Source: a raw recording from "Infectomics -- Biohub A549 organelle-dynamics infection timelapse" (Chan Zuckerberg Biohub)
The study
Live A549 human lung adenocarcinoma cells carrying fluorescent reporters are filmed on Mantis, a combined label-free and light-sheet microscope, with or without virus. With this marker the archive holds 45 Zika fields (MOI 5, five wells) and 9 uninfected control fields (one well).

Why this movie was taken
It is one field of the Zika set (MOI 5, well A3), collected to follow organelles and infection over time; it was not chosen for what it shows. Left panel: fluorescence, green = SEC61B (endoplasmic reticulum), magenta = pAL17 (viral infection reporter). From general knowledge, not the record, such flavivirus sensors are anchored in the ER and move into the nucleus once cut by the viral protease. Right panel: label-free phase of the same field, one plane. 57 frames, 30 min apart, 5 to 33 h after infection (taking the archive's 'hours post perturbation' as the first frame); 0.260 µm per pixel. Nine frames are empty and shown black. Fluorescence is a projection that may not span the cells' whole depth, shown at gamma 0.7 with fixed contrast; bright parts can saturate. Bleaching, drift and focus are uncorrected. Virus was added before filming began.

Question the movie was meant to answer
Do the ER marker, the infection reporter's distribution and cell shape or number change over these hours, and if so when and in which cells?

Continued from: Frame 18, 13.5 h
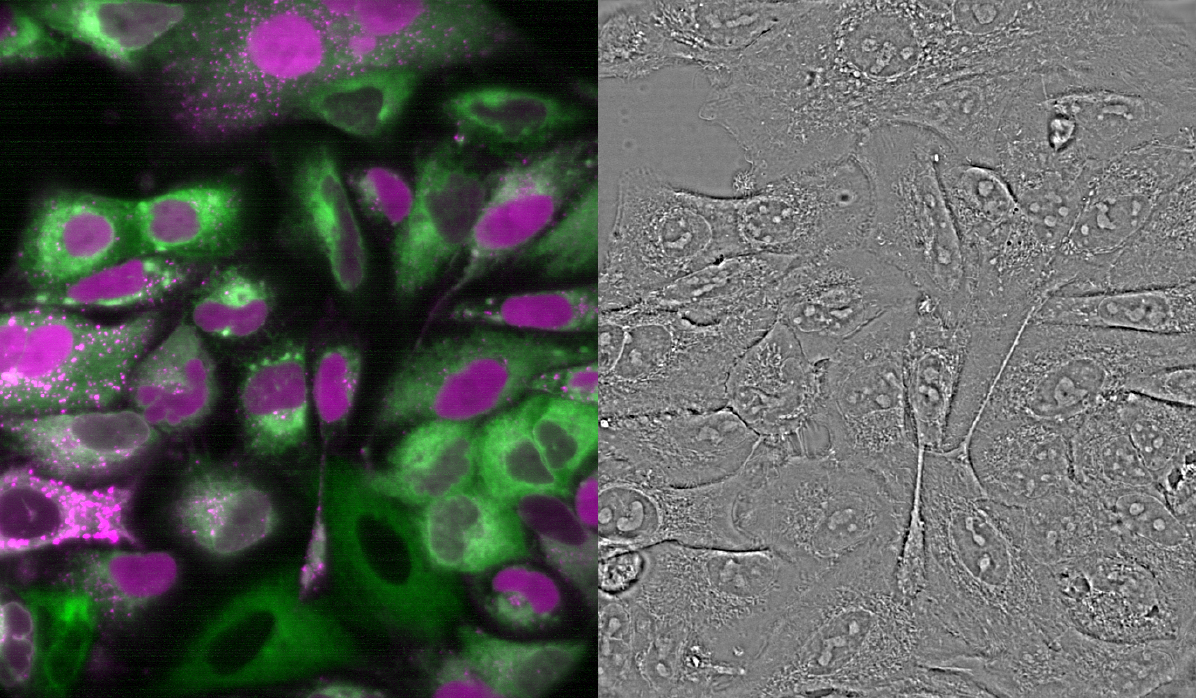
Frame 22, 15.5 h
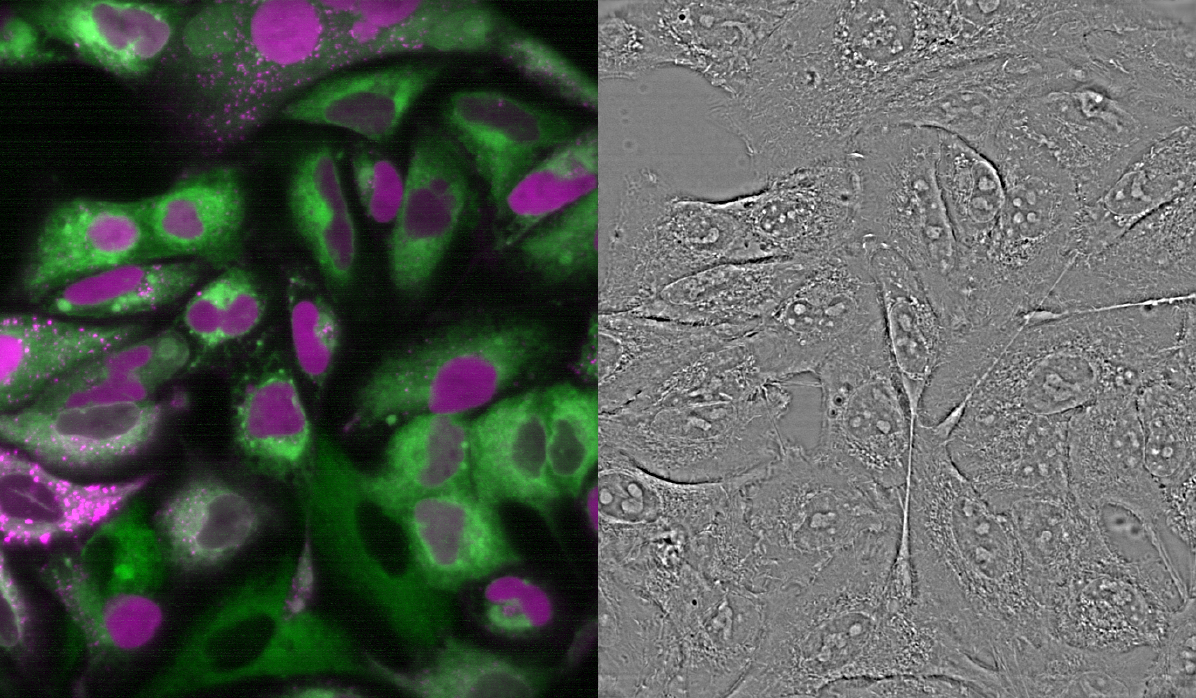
ER remodelling persists and may extend to a third cell, alongside a reporter switch that is now plain. In the upper of the two adjacent cells, the nucleus deepens from a bend into two lobes around the SEC61B mass. Its neighbour's ER cap spreads partly around the nucleus, which becomes angular. The spindle-shaped cell's oval nucleus also turns kidney-shaped around a small pocket of SEC61B and pAL17 puncta. Nuclear pAL17 is about twice the cytoplasmic level in both adjacent cells, and over four times in the left cell of the upper-left pair. Several cells keep the uninfected-like pattern, including the pAL17-packed cell and the pale cell above it, so the change is cell by cell. Growing Zika compartments would explain ER mass and reporter together, although cytoskeletal pulling could bend nuclei too, especially in the stretched migrating cell.

The crescent-nucleus cell elongates and its nucleus is drawn into connected lobes; a rounded SEC61B-positive body enlarges at its leading end, perhaps a bleb or vacuole. A cell with SEC61B but almost no pAL17 moves into the lower-left gap with a bright juxtanuclear ER focus, yet could not report infection.

The spindle-shaped cell advances again, still tethered. Its neighbour's thick tail thins abruptly by 14.5 h, leaving an adherent stub.

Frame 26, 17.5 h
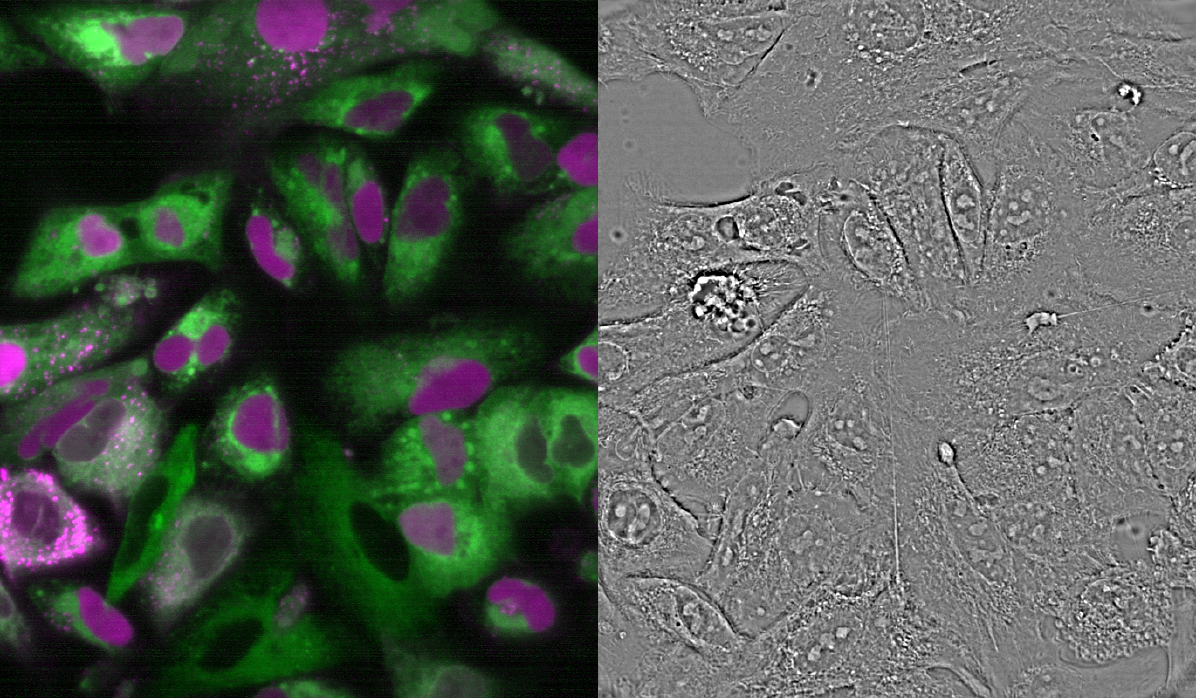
The first convincing death occurs in the elongated cell beneath the adjoining pair at the upper left. Spread at 16.0 h, it contracts by 16.5 h with reporter still in an angular nucleus. By 17.0 h the nuclear signal is gone, SEC61B and pAL17 remain only in small vesicle-like fragments, and phase shows a refractile, bubbling mass. Two earlier blebbing cells proved to be dividing, but this one has neither formed daughters nor re-spread by 17.5 h, so apoptosis or a related lytic death is likely. It had switched its reporter beforehand: nuclear pAL17 rose from about 1.5 times the cytoplasmic level at 12 h to 3 times at 16 h. That makes Zika a plausible cause, though occasional cells die for other reasons.

By now about three-quarters of measured nuclei outshine their cytoplasm in pAL17. In the two suspected cells the ER change persists: the upper nucleus narrows to two lobes joined across the SEC61B mass, and the lower keeps its dense cap. At the lower right, however, a nucleus curved around ER becomes rounder, so such indentation can relax and is weak evidence alone.

The spindle-shaped cell advances into the upper cluster, drawing its tether into a thread. The crescent-nucleus cell's rounded body shrinks.

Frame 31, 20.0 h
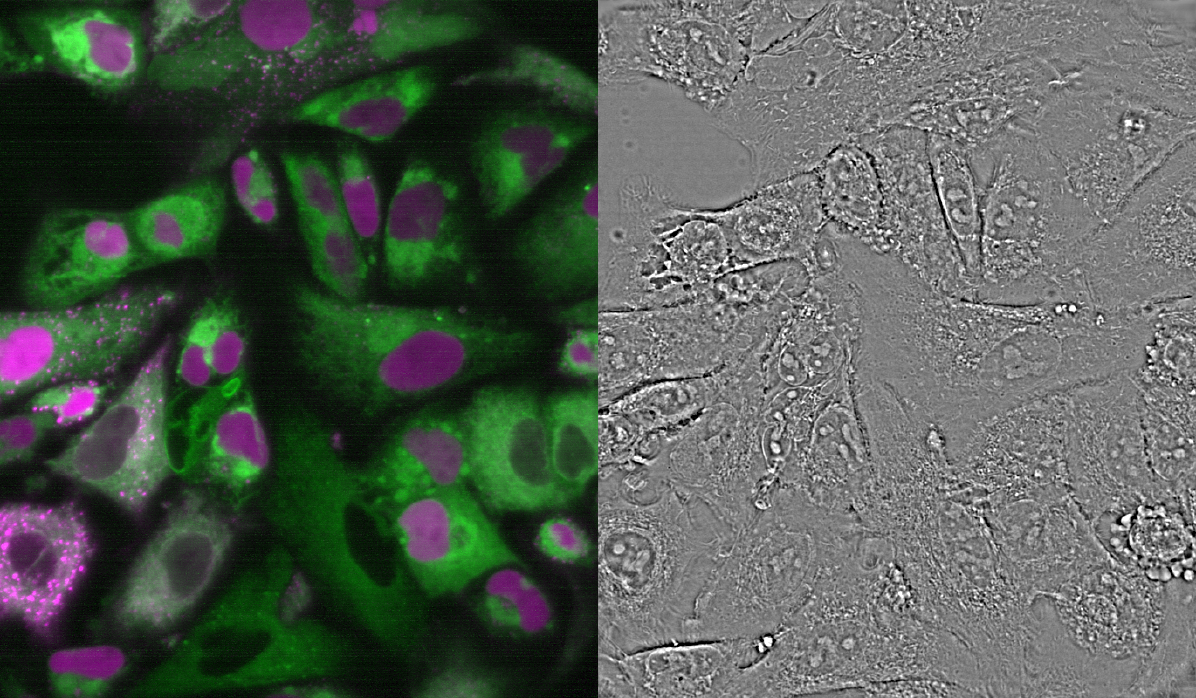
The SEC61B-rich cell with almost no pAL17 reshapes its nucleus sharply. Still an elongated spindle at 18.0 h, it retracts by 18.5 h toward the two suspected cells as SEC61B outlines several dark compartments, which persist at 20.0 h. Phase places bright nucleoli inside the larger ones, so these are mainly lobes of a reporter-poor nucleus edged by its envelope, not vacuoles; a smaller bright ring lies apart and may be an ER vesicle. Mechanical squeezing between neighbours could lobe the nucleus, as could infection, which this cell cannot report.

A cell that moved in at the lower right rounds up and blebs by 19.5 h while keeping a compact nuclear pAL17 pool, unlike the earlier mitotic cells; early death is possible. The dead cell's remains shrink, supporting my earlier reading.

The two suspected cells keep their ER masses while their reporter shift deepens: in the lower one nuclear pAL17 climbs from 2.4 to about 4 times the cytoplasmic level, mostly because the cytoplasm empties. A lower-right nucleus curves around a newly distinct SEC61B pocket. The spindle-shaped cell loses its tether and compacts.

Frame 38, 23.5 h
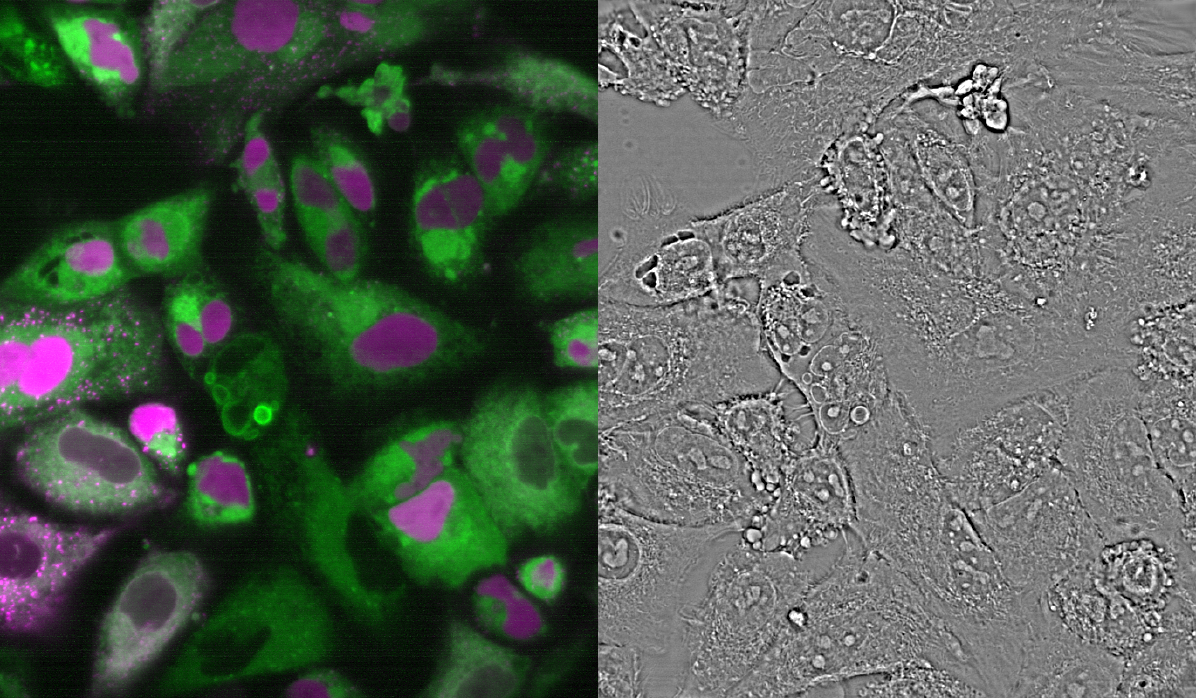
Cells that switched their reporter now show ER stress in several forms. In the left cell of the upper-left pair, whose nuclear pAL17 reaches about nine times the cytoplasmic level, SEC61B parts around clear spaces at the outer end, matched by vacuoles in phase. Swollen ER, as Zika produces in other cells [PMC7508361], is plausible. In the SEC61B-rich cell with little pAL17, the compartments round up by 22.0 h and persist at 23.5 h. The largest still holds a nucleolus and is a nuclear lobe; the small rings and one bright sphere hold none and could be ER vesicles or micronuclei.

A second death is likely in the SEC61B-positive cell above the central cluster: still spread at 22.0 h, it becomes a blebbing rosette by 22.5 h and has formed no daughters an hour later.

At the left, a small pAL17-rich cell curves its strong signal around an ER mass, then rounds up with bright nuclear reporter; compaction may add to this. The lower suspected cell also contracts, condensing its ER around an angular nucleus. The lower-right blebbing cell remains rounded, arguing against mitosis.

Nuclear pAL17 outshines cytoplasm in most measured nuclei, typically by more than twofold, whereas uninfected nuclei stay near half.

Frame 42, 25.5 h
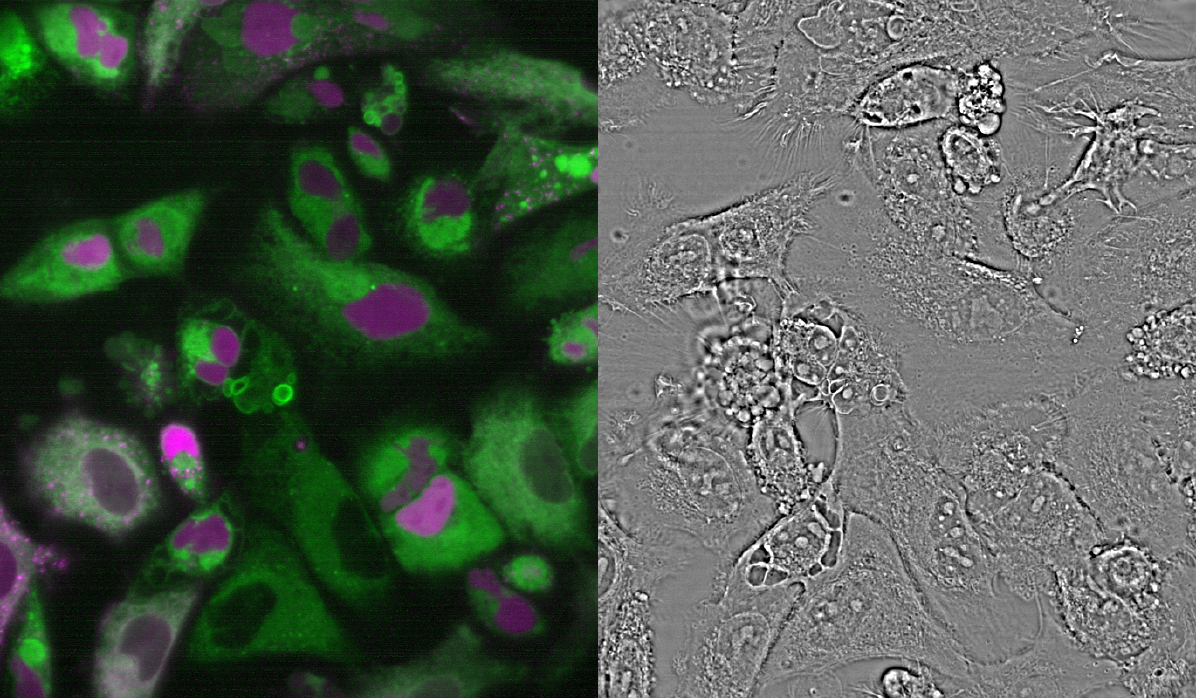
Vacuolation now reaches the two suspected cells, both with reporter in their nuclei. In the lower one, the angular nucleus becomes notched above a dense SEC61B mass from 24.5 h, while thin ER strands border dark spaces matched by large vacuole-like compartments in phase. By 25.5 h, SEC61B also loops around clear spaces in the upper cell. These spaces lie outside the nucleus and hold no nucleoli. Swollen ER would fit Zika's known effect, but fluid-filled vacuoles pressing on ER could look similar. Both cells had moved pAL17 into the nucleus hours earlier, so here the reporter switch precedes vacuoles.

The large binucleate, pAL17-rich cell at the left dies abruptly. Spread at 25.0 h with saturated nuclear signal, by 25.5 h it is a blebbing mass with faint ER fragments and less than a tenth of its reporter signal. Mitosis would retain reporter in the cytoplasm, so membrane rupture is likely, although rounding may lift part of the cell out of the imaged depth. At the upper right, another cell retracts into a star shape and loses nuclear pAL17 by 25.0 h; it is probably dying, though mitosis remains possible. The bright ER clumps beside it lie in a neighbour at the edge.

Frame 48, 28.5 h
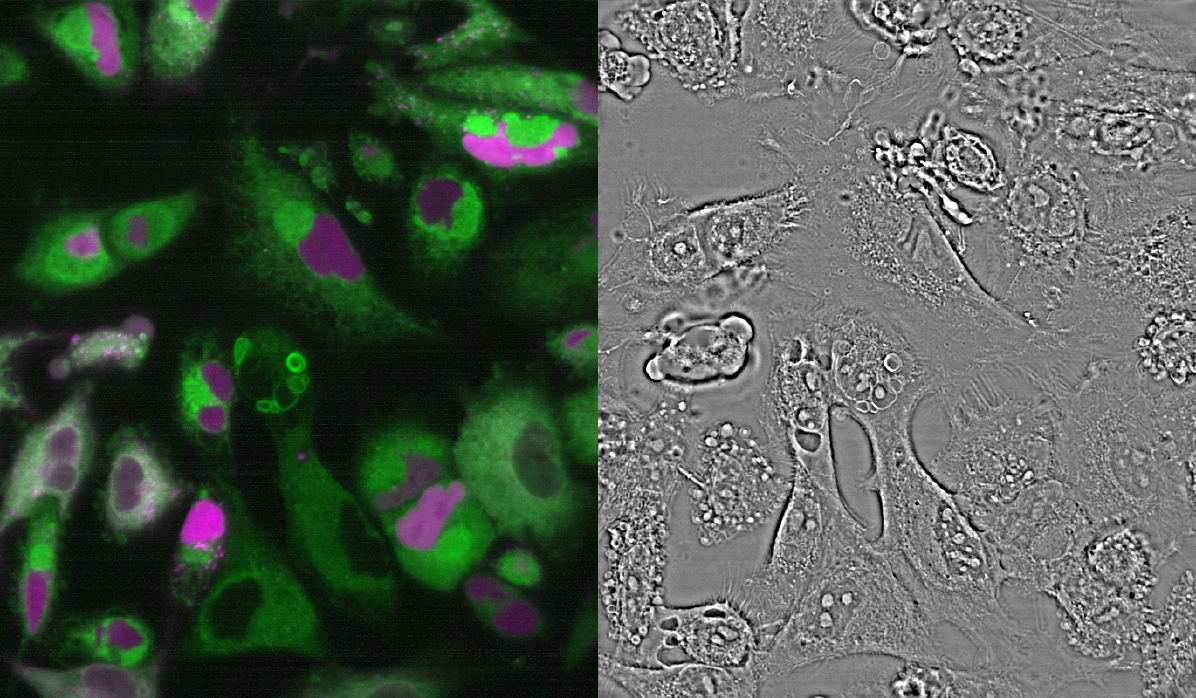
Division and death proceed side by side. At the left, a pale cell whose pAL17 overlaps SEC61B rounds up by 27.0 h around a dark central plate, probably metaphase chromosomes; two daughters appear by 27.5 h and flatten by 28.5 h. Its nuclear pAL17 had stayed at 0.5 to 0.8 of the cytoplasmic level for some 18 h, as in uninfected cells, so it probably still cycles because little protease is active.

The large upper cell, by contrast, disappears between 25.5 and 26.0 h after carrying nuclear reporter since about 11 h. Fibres remain on the substrate, and a refractile, bubbling mass with little pAL17 stands at the upper edge by 27.0 h, probably its collapsed body.

In the upper cluster, a cell with an intact nucleus at 26.5 h becomes a blebbing rosette by 27.0 h and then SEC61B-positive fragments, a likely apoptotic death. The left corpse compacts with two large blebs and regains only about a quarter of the living cell's reporter signal, so most of the loss was probably real.

A cell entering at the upper right has very strong nuclear pAL17 curved around dense ER masses, a clear pairing of both expected infection signs. Vacuoles persist in the upper suspected cell.

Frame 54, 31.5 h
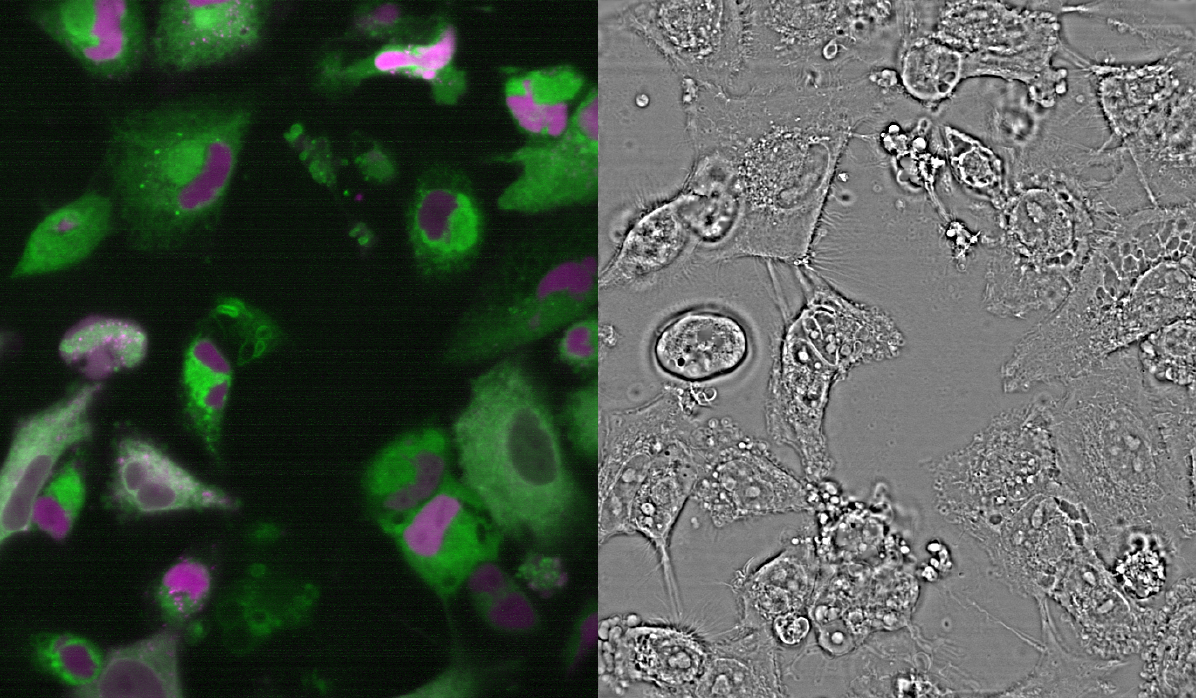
Cell death now accelerates, and strikes cells with and without measurable reporter. The right-hand cell of the pair at upper left, which had carried strong nuclear pAL17, becomes a blebbing rosette by 29.0 h, its nuclear signal lost, and has not re-spread. At lower centre, the broad SEC61B-positive cell with almost no pAL17 blebs by 29.5 h; its spindle-shaped neighbour retracts onto it by 30.5 h, leaving fibres, and by 31.0 h both are a lumpy mass with faint ER remnants. Apoptosis is likely, but neither could report protease activity.

The multilobed SEC61B-rich cell survives this neighbour's loss and re-spreads into a fan, while its SEC61B-edged lobes and vesicles flatten into narrow loops, showing compliant compartments. The left corpse rounds into a smooth oval that holds its reduced reporter signal steady.

A second cell with very strong pAL17 enters at the top and contracts by 31.0 h. The broad cell that began right of centre has migrated up the left side of the opening gap. Its nucleus now bends around an ER mass, long after its reporter moved: nuclear pAL17 was already over twice the cytoplasmic level at 13.5 h and is now nearly four times.

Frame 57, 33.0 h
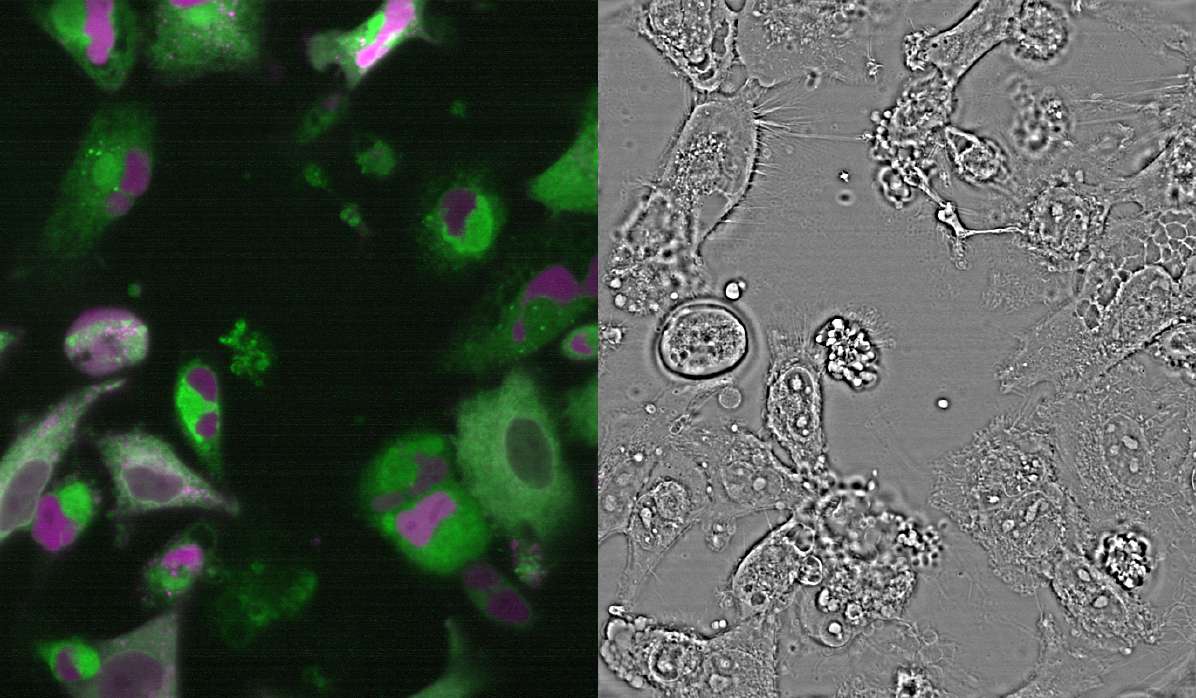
The multilobed SEC61B-rich cell with little pAL17 finally dies. By 32.0 h its fan has retracted, by 32.5 h it blebs, and by 33.0 h SEC61B marks only a beaded cluster, so its re-spreading was a brief reprieve. Its nucleus had been lobed since 18.5 h and small SEC61B-edged vesicles had been present since about 22 h; the final fragmentation resembles apoptosis. Its bilobed neighbour survives with its ER mass and nuclear reporter, while a right-edge cell keeps a honeycomb of vacuoles in phase.

At upper left, the remaining cell of the pair, present at 31.5 h, becomes a rosette by 32.0 h and debris by 32.5 h. The migrated broad cell narrows, its nucleus now divided into lobes beside its ER. The strongly pAL17-positive cell at the top re-elongates, so its contraction was not death.

Overall, most followed cells moved pAL17 into the nucleus from about 11 h, gathered ER beside it, and several then died, while a few with cytoplasmic reporter stay spread. The reporter-positive layer has shrunk from about 73% of the field at 5 h to 34%, whereas it roughly doubled in uninfected fields. Zika infection is the likely cause of this divergence, although individual deaths are not proven to be viral.

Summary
SEC61B marks the ER, where Zika virus translates and replicates, and cutting of pAL17 by the viral protease should send signal into the nucleus. From 5 to 11.5 h the A549 cells mainly migrate and divide. At least five divisions finish in that time, and mitosis itself disperses and reimports nuclear pAL17.

The reporter then switches in most cells. No measured nucleus is clearly brighter than its cytoplasm until 9.5 h; about half are by 12 h and about three-quarters by 17.5 h. Three uninfected fields, all from one well and two overlapping, stay near a ratio of 0.6 throughout. A second infected well switches at the same time.

From 12.5 h ER gathers into juxtanuclear masses that bend or lobe nuclei. Vacuoles appear from about 20 h in some switched cells. Death begins around 17 h and accelerates from about 25 h. Reporter-positive area falls from 73% to 34% of the field, while in uninfected fields it roughly doubles. A few cells keep pAL17 in the ER, and one of them divides at 27–28.5 h.

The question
Yes, largely. Reporter, ER, cell shape and number all change, in that rough order. The large upper cell, the left binucleate cell and the broad cell right of centre cross from cytoplasmic to nuclear reporter at 10.5–12 h without dividing. Puncta also fade in uninfected cells, so the nuclear-to-cytoplasmic ratio is the better evidence. The broad cell's nucleus is still a smooth oval at 23.5 h and bends around ER by 31.5 h, so there protease signal precedes visible ER reorganisation; in the adjacent pair of daughters both appear at 12–13.5 h. The timing matches a similar sensor in dengue infection, which starts near 8 h and reaches half-maximum near 14 h [PMC9640912]. Uninfected cells neither switch nor thin out, so Zika infection is the likely cause. Viral protein was not stained, deaths of single cells are not proven viral, and cells with almost no pAL17 cannot report.

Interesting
1. Some cells keep pAL17 with SEC61B at 0.5–0.8 of cytoplasmic level in the nucleus for many hours despite MOI 5, and one divides. They may have escaped or resisted infection, or become infected late. The contrast is clear; its cause is uncertain. Staining the same cells for NS3 and double-stranded RNA, and for interferon responses, would separate these.

2. Nuclei stay bent around ER masses for hours, as in the bilobed cell from 13.5 to 33 h. In other cells Zika gathers ER into a viroplasm beside a bean-shaped nucleus in about a fifth of infected cells at 12 h and four-fifths at 24 h [PMC8699624]. Uninfected cells here can also have lobed nuclei, so shape alone is weak evidence. Lamin, tubulin and viral-protein staining with electron microscopy, and brief microtubule inhibition, would test what bends them.

3. There may be several death routes; confidence is moderate. The left binucleate cell collapses within 30 min without obvious earlier vacuoles, losing most of its reporter, and ends as a smooth oval. Others fragment into rosettes. The upper suspected cell survives its vacuoles to 33 h, and the low-reporter cell's largest apparent vacuoles were nuclear lobes containing nucleoli, so vacuoles do not simply predict death here. A luminal ER marker, caspase and membrane-integrity reporters, and caspase inhibition in infected and uninfected cells could distinguish the routes.

